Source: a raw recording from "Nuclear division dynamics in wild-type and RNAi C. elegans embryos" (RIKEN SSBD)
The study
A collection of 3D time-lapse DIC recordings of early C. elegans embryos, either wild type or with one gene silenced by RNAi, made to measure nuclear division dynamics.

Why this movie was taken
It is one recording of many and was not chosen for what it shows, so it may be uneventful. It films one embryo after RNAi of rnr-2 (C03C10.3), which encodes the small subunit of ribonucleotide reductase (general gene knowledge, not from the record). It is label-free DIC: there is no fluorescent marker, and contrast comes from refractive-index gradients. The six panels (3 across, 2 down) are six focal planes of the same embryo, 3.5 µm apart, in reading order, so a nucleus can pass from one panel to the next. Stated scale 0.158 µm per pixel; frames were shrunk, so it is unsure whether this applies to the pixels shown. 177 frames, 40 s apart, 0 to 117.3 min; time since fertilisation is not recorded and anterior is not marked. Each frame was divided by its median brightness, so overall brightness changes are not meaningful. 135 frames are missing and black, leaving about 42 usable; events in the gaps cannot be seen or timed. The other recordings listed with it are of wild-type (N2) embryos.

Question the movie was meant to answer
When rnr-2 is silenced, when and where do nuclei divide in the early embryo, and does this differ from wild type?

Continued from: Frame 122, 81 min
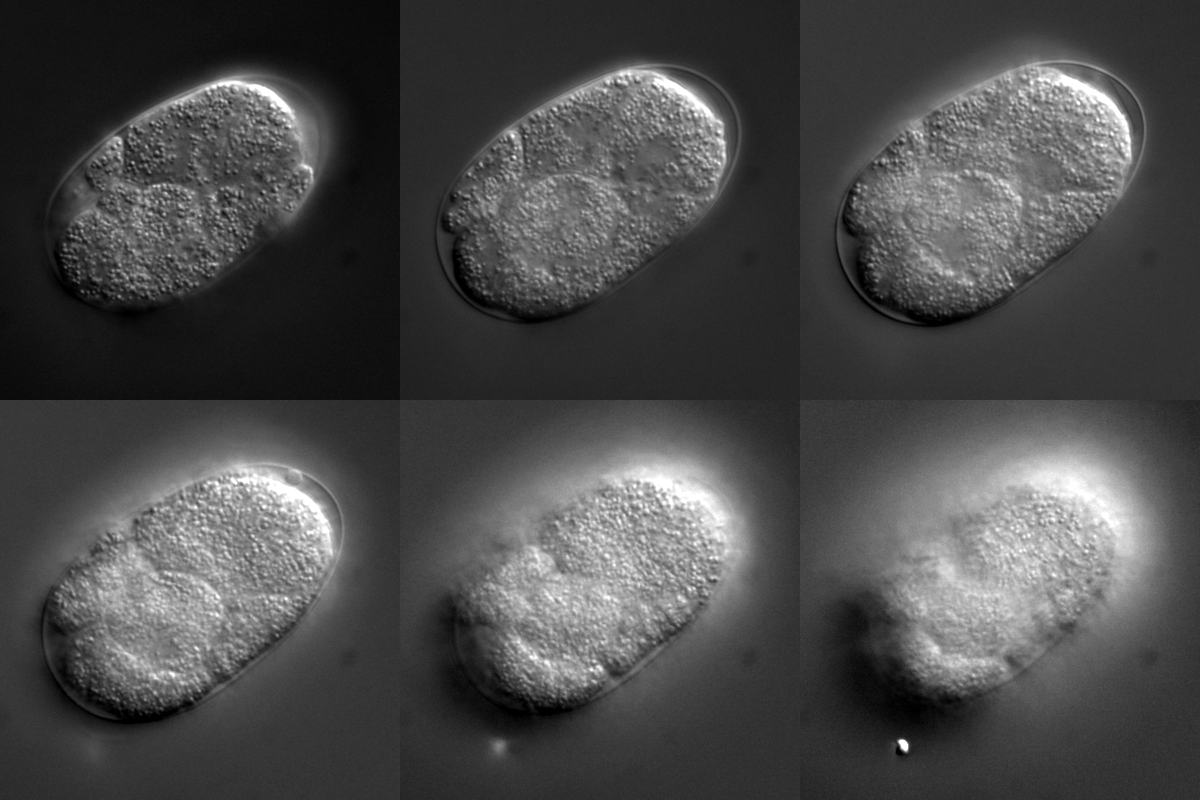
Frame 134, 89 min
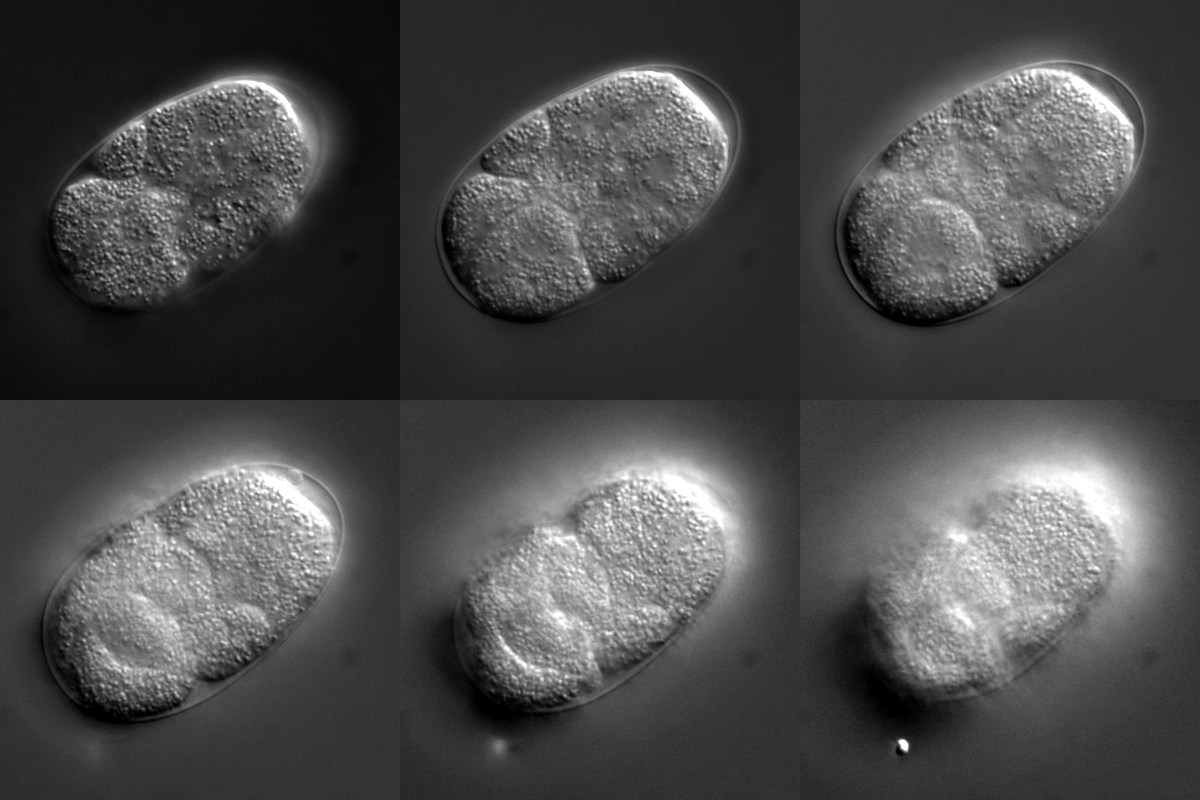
The central cell has probably cleaved, although its furrow was not caught. At 82 min it was still one large rounded body, extending into the fifth plane. By 86 min that outline had faded as the posterior group drew together. By 89 min a smaller round body lies posterior-ventrally in planes two to five, beside a second rounded profile toward the dorsal side in the fourth and fifth. Alternatively, the same cell moved posteriorly while a neighbour rounded up.

The posterior group now meets the anterior mass at a steep border that ends in a ventral cleft, consistent with renewed cortical tension. The small dorsal-posterior lobe persists behind a deeper cleft, which favours a small cell or fragment over the bleb considered at 81 min, whereas the posterior and anterior-ventral bulges have smoothed away.

The anterior mass keeps diffuse clear zones with few resolved partitions, so some cleavages there may have failed. Crisp nuclei are still absent; damaged DNA could explain this mismatch, but DIC cannot show it.

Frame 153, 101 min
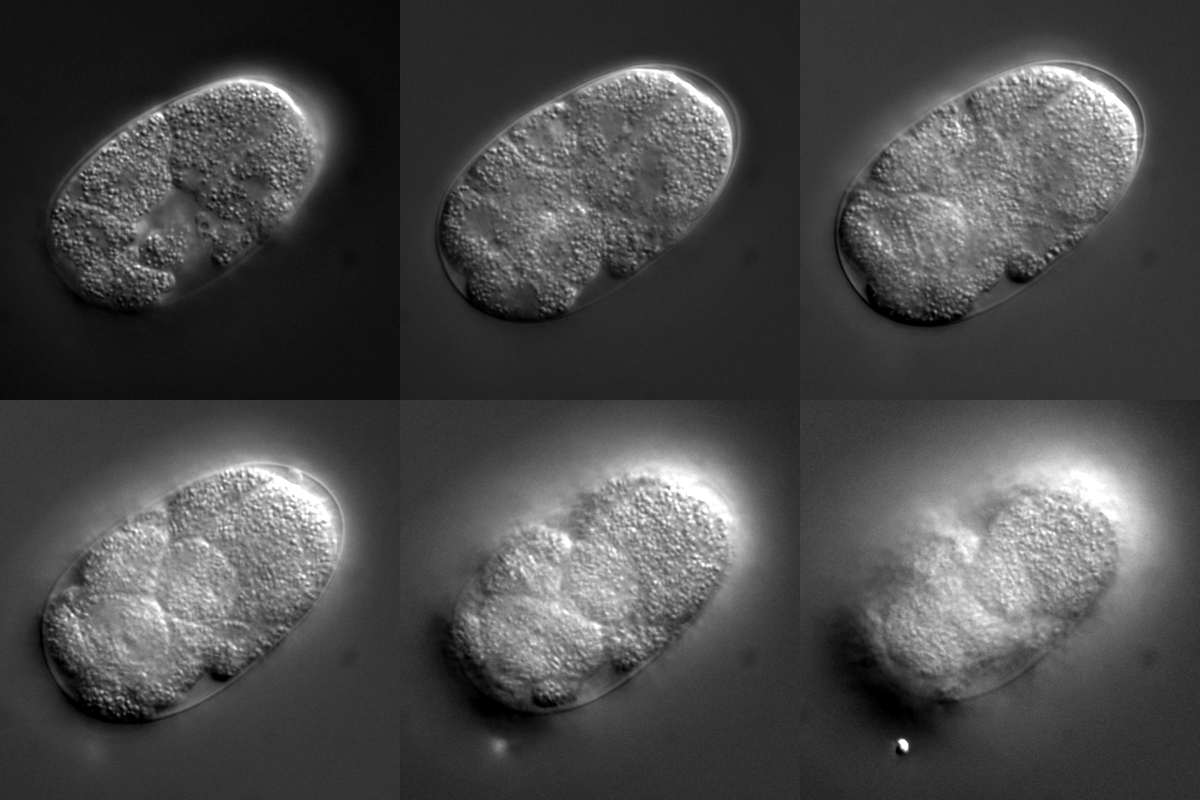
The posterior group has resolved into separate adhering cells, probably because at least one cleavage closed and the cells then relaxed, although the 12-minute gap hides the furrows. In the fourth plane a dorsal, a rounded central and a posterior-ventral cell now meet at sharp borders, two of them still distinct in the fifth. This strengthens the cleavage inferred at 89 min. The deep dorsal-posterior cleft has closed, and the small lobe it set off is now part of a broader profile, so it was probably a cell or lobe that spread or fused rather than a stable fragment.

The ventral side is more disordered. Small granular bodies sit in the ventral cleft and at the posterior-ventral surface, and a smooth, yolk-poor area lies between granular clumps in the first plane. Blebbing, uneven cleavage or thin, spreading cells could produce these.

The posterior-ventral cell has a rounder clear patch, possibly a re-forming nucleus, but no complete rim. The anterior mass shows only a faint new border near its pole. Cortical division still appears to outpace nuclear recovery, with unreplicated DNA a plausible, unseen cause.

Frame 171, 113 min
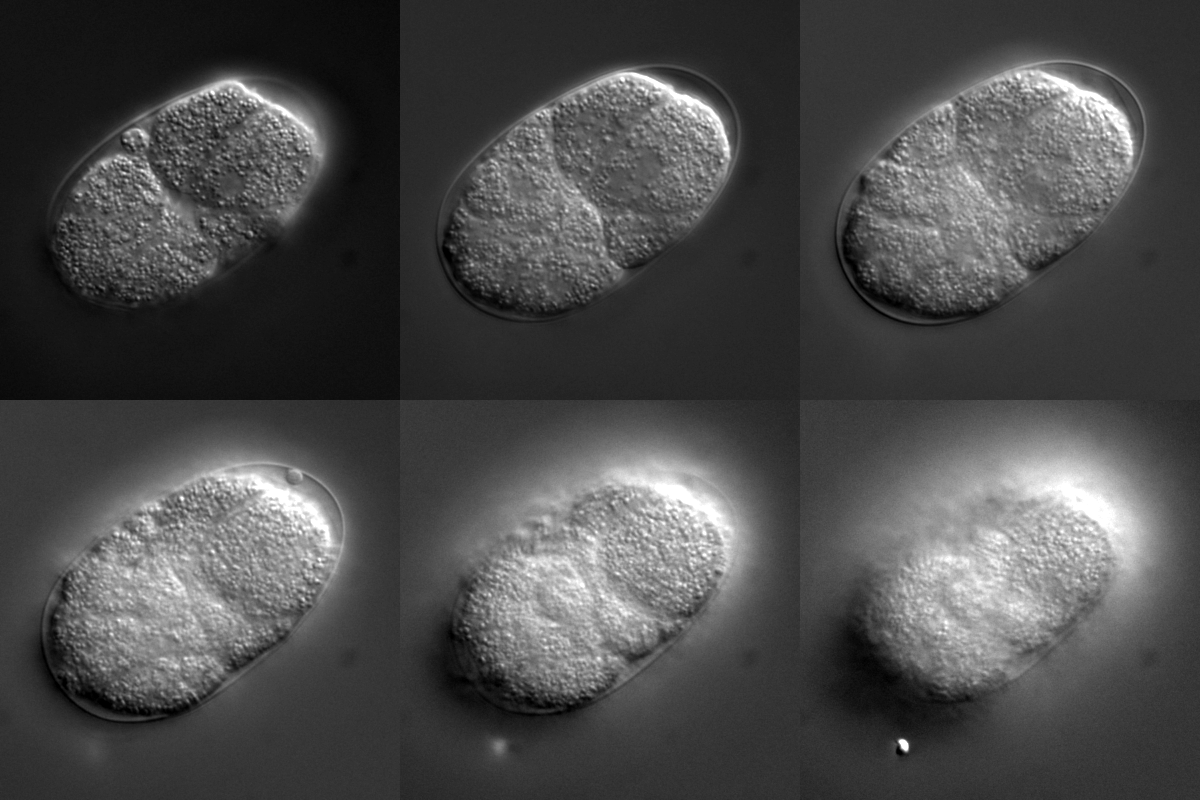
The embryo is contracting into two compact masses, and cell borders within the posterior one become harder to see. At 103 min the posterior cells were still clearly separate, the dorsal one rounding behind a deeper cleft, and a small, smooth round patch lay in the anterior mass. By 113 min the posterior cells form a smooth-surfaced, granular mass, but several faint internal borders remain in the second and third planes. Flattened, overlapping contacts therefore explain the change better than merging cells.

The anterior mass draws back from the shell, exposing the probable polar body at that pole, and meets the posterior mass along a sharp border; rising cortical tension probably drives this. An oblique border crosses its upper planes and ends in a shallow surface notch. It was already present at 101-103 min, so it is probably a lasting partition, and a second border sets off a ventral cell. Small bodies in the dorsal cleft may be blebs.

Clear patches remain without a convincing nuclear rim. Wild-type embryos about 85 min after first cleavage have over twenty small cells with distinct nuclei; this one resolves about seven or eight larger profiles. Cortical activity persists, but productive division is failing or badly delayed, consistent with replication failure but not specific to it.

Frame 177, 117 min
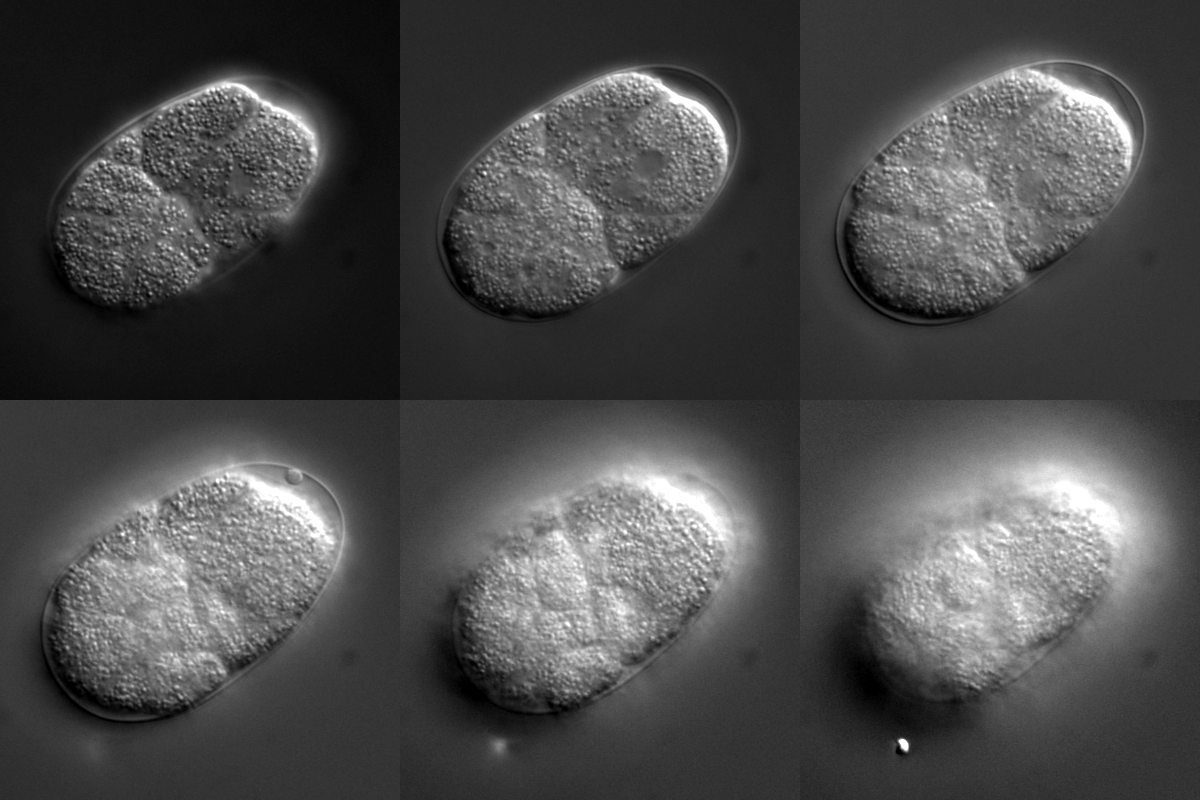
One anterior cell is probably re-forming a nucleus. A vague smooth patch at 113 min is already a bounded disc about 4 µm across by 114 min, and by 117 min it is a compact, clear disc of about 5 µm in the second plane. If nuclear, it is the clearest since the pronuclei, so envelope assembly is not abolished. It is small for so large a cell: wild-type nuclei in two- to four-cell embryos are 7-9 µm across. That could mean little DNA, but its content is unknown. A second, less sharp smooth patch lies close by, perhaps a centrosomal zone, a fragment of nucleus or a vacuole.

The oblique border in the anterior mass and its surface notch stay in place, so that partition is stable. Posteriorly, borders sharpen between several profiles in the third and fifth planes, as expected of cells that were flattened together rather than merged.

The recording ends with about seven or eight resolvable profiles, far fewer and larger than typical wild type. Early unequal cleavages succeeded, but later division lags badly, consistent with nucleotide-starved replication; missing frames and a single embryo prevent exact timing or proof of cause.

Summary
An early *C. elegans* embryo cleaves by coupling DNA replication and chromosome segregation to spindle-guided cortical furrows. The recording starts in a zygote with a deep pseudocleavage furrow. The maternal pronucleus reached mid-cell by 3 min, the pronuclei met by 11 min and the furrow relaxed by 15 min. The pronuclei then waited: their envelopes broke down only at about 20 min, some 17 min after mid-migration, against about 5 min in unstressed embryos and 23 min under nucleotide starvation (PMC5058509). The first cleavage, between 21 and 28 min, was unequal, giving AB and a smaller P1, so polarity probably worked.

Crisp nuclei did not reappear, whereas wild-type daughters show them within minutes. AB reached an anaphase-like shape by 40 min and was furrowing at 45 min; its partition stayed faint and was convincing only by 57 min. P1 furrowed unequally at 46-47 min, giving a four-cell-like embryo. Contractions, clefts and relaxations followed, with a probable EMS cleavage around 69-73 min, but lineage was lost. At 117 min about seven or eight large profiles and one small probable nucleus remained. Nucleotide-starved replication could explain this, but no DNA was seen.

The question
Partly. The zygote entered mitosis at about 20 min, clearly late, and cleaved between 21 and 28 min into anterior AB and posterior P1. AB became blocky 18-20 min after pronuclear breakdown (wild-type recordings 15-16 min) and furrowed between 40 and 45 min. P1 furrowed 25-27 min after breakdown (wild type about 18-19 min). Order was normal, but both cells were late, P1 more so. Later divisions cannot be reliably assigned or timed, and nuclear division was not followed because nuclei were missing from 28 min until about 114 min. The final cell number is far below wild type. One embryo, large gaps and no matched RNAi control prevent attributing all this to rnr-2, but a first-cycle delay matches that reported for the partner subunit RNR-1 (PMC4521082).

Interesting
1. Mitotic entry was delayed about threefold in the zygote, then modestly in AB and more in P1. P1 furrowed at least 6 min after AB became blocky, against about 3 min in wild type. This pattern fits an active replication checkpoint that is stronger in P1 and eventually gives way. Confidence is moderate. Test: repeat with and without *atl-1*/*chk-1* co-depletion, beside vector-only controls, at full frame rate.

2. Cortical rounding, clefting and relaxation continued although nuclei stayed indistinct. RNR-1 depletion gives anaphase bridges and a "cut" first division (PMC4521082), so cells here may have cycled with torn DNA. Confidence is moderate for the cortical activity, low for its cause. Test: image myosin, histone and a nuclear-envelope marker together.

3. AB's partition was deep at 45 min, then only a faint line in the upper planes until 51-57 min, whereas P1's boundary was continuous by 49 min. Chromatin bridges might stall AB's furrow, or a tilted partition may simply have left focus. Confidence is low. Test: membrane and histone reporters in full 3D, with nucleoside supplementation as a rescue.

